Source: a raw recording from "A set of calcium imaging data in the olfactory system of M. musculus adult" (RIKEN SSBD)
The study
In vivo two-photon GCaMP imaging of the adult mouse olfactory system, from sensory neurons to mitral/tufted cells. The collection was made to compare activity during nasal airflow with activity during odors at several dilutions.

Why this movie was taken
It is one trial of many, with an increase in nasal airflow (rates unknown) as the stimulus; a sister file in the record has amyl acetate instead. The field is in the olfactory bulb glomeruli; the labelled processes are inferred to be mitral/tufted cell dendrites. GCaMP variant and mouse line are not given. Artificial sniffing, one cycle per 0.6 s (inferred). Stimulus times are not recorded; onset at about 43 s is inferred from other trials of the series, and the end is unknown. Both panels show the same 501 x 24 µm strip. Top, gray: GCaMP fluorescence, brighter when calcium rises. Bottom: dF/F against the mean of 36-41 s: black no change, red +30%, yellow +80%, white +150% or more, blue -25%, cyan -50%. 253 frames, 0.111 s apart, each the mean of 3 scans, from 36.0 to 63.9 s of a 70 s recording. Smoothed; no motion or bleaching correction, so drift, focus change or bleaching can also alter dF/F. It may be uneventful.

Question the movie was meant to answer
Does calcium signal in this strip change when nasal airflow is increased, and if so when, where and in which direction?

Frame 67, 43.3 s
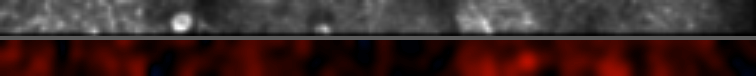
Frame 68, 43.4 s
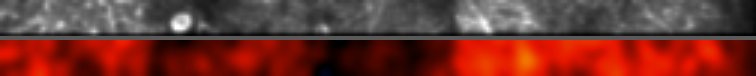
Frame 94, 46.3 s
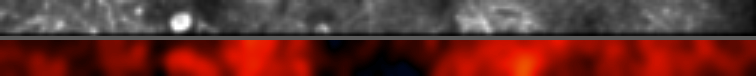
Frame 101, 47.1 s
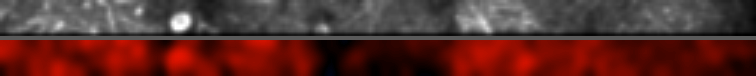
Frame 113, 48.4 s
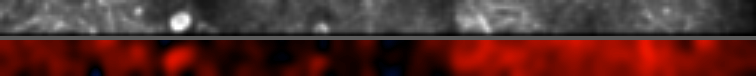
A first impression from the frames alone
The first airflow-driven rise is nearly simultaneous across territories that later peak at different sniff phases. At 43.3-43.4 s the tuft, the far side and the late territory all rise within about two frames, and the tuft makes the largest first step. In later sniffs the far side leads the tuft by about 0.1 s, and the late territory peaks when the others are low (48.6-48.7 s and 50.3 s). The phase order is therefore missing or compressed in the first cycle. Inference: the flow step itself may give a synchronous mechanical or sensory drive, and the staggered timing appears as inhibition or adaptation builds. Alternatively, the slower growth of the late territory, which peaks near 44.5 s, could hide a later component. One onset at 0.111 s per frame cannot decide.

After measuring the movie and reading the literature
Airflow response starts together; one timing difference survives
When airflow through a mouse's nose was increased, four patches of the olfactory bulb brightened at about the same moment, and in the one comparison that could be tested (one patch against another) the usual difference in sniff timing was already there in the first sniff.

The tests that would decide this cannot be run here: there is one airflow trial, no flow trace and no unaveraged scans. A null test run during checking also removed part of my first reading. A smooth step without any sniff rhythm gives tuft and right a first-cycle "lag" of +0.16 s, close to the +0.12 s measured, so nothing can be said about their phase in that cycle.

When airflow is raised, calcium rises in 4 of 4 territories (left field, late, tuft, right) within the same two frames, 43.3-43.4 s, with fitted starts between 43.165 and 43.235 s. Averaging three scans into 0.111 s frames, and smoothing, could by themselves make lags of about 0.1 s look simultaneous: a simulated 0.1 s delay is recovered only as 0.08±0.10 s. The usual 0.09 s between left and tuft could therefore be hidden.

Averaging does not explain the one difference that survives. Later, the late territory crests 0.17 s before the left field, the same as 0.43 s after it. In the first sniff the left crests at 43.54 and the late territory at 43.92 s, in 4 of 4 and 3 of 3 subfields, which are not independent, and its fitted lag (-0.24 s, amplitude 7.1%) lies outside the middle half of the no-rhythm null (0.00 to +0.20 s, 2.4%). One estimate goes against this: a one-cycle window that includes the step gives about 0. So "phase order missing" is wrong for this pair and undecided for the other two territories, which show no resolved lag in cycle 2 and whose crests near 44.5 s precede the left's.

In the first second or so tuft and right rise by about 80-90% with about 2% ripple, no more than roughly the null gives, against 6-7% later; left and late keep theirs. A flat step fits tuft and right, a scaled sniff waveform fits left, and late cannot decide. The best reading is a shared, mostly tonic onset added to a standing rhythm. Its cause, mechanosensory or other, is untested, as is any role of inhibition or adaptation. Coincidence remains a serious rival: the step fell near phase 0, when late's drive was already high.

Motion, duplicated frames and clipping do not account for it. In the one odor trial the joint start is absent.

The nearest paper opened, PMC8059884, already separates tonic from respiration-coupled input. What is left is one trial with an airflow step. The likely source paper (Iwata 2017) could not be read and may plot this trial.

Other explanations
1. Coincidence with sniff phase (about 20%). The step falls near phase 0, where late's estimated drive is already near its highest, so a gain step would start it at once. For: own-phase template 3.5% vs 8.0-8.8% for another territory's phase. Against: a flat step fits late about as well, and the scaled template does worse for tuft and right.

2. First reader's view, synchronous first cycle with timing emerging later (about 15%). For: near-equal onsets; tuft and right have no resolved lag in cycle 2. Against: late-left difference already present in cycle 1, and order present before the step. Still open for tuft and right.

3. Indicator nonlinearity or slow decay hides tuft and right timing early (about 10%). Decay fits after the end are 0.6-1.2 s. Display clipping is too small, 0.7% of tuft pixels. Indicator saturation itself is untested.

4. Movement, focus or scattered light (about 5%). Against: sub-pixel shift, sharp edges near columns 308 and 455, weak strip in between, and left rising in odor without early late rise.

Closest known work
NEAREST: PMC8059884 (opened): glutamate input to mitral/tufted cells has tonic and respiration-coupled components that differ by glomerulus and odorant and adapt. Same: tonic plus rhythmic split. Differs: odor and a glutamate sensor. Left as new: a joint calcium onset to an airflow step, with one phase difference kept in the first sniff, in one trial.

PMC7378796 (opened): mitral and tufted cells lock to sniffing; GCaMP shows it with a 75-100 ms delay; cites Iwata 2017 for a phase advance with increased frequency of artificial airflow. No flow step or first-cycle comparison in the passages read.

PMC6597857 (opened): two-photon imaging with artificial inhalation; varied onset and peak latencies; clean-air responses in 22 of 231 superficial tufted cells and 0 of 89 mitral cells. Odor, inhalation-averaged.

PMC3610170 (opened): anesthetized time courses predicted by adding sniff-triggered averages with amplitude depending on sniff number. Same additive logic; different stimulus.

PMC3027679 (opened): flow rate reshapes rat bulb activity; airflow alone gives respiration-patterned firing. Electrophysiology, no step onset.

PMC8578712 (opened): first-inhalation onset latencies with drugs. Odor.

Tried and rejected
My own claim that tuft and right keep their phase in cycle 1: withdrawn after the no-rhythm null gave a similar lag. One-cycle phase from 43.20 s: includes the step and is window-dependent. Scatter or neuropil spill into late: rejected by sharp edges, the weak strip in between and the odor trial. Motion or duplicated frames: rejected. Display clipping as main cause: rejected. Scaled sniff waveform as sole account of all four: rejected for tuft and right. Tuft as fastest starter: an amplitude effect once normalised. Odor trial as a strong positive control for onset lag: weak, 0.11±0.07 s. Own-phase gain step for late: not excluded.

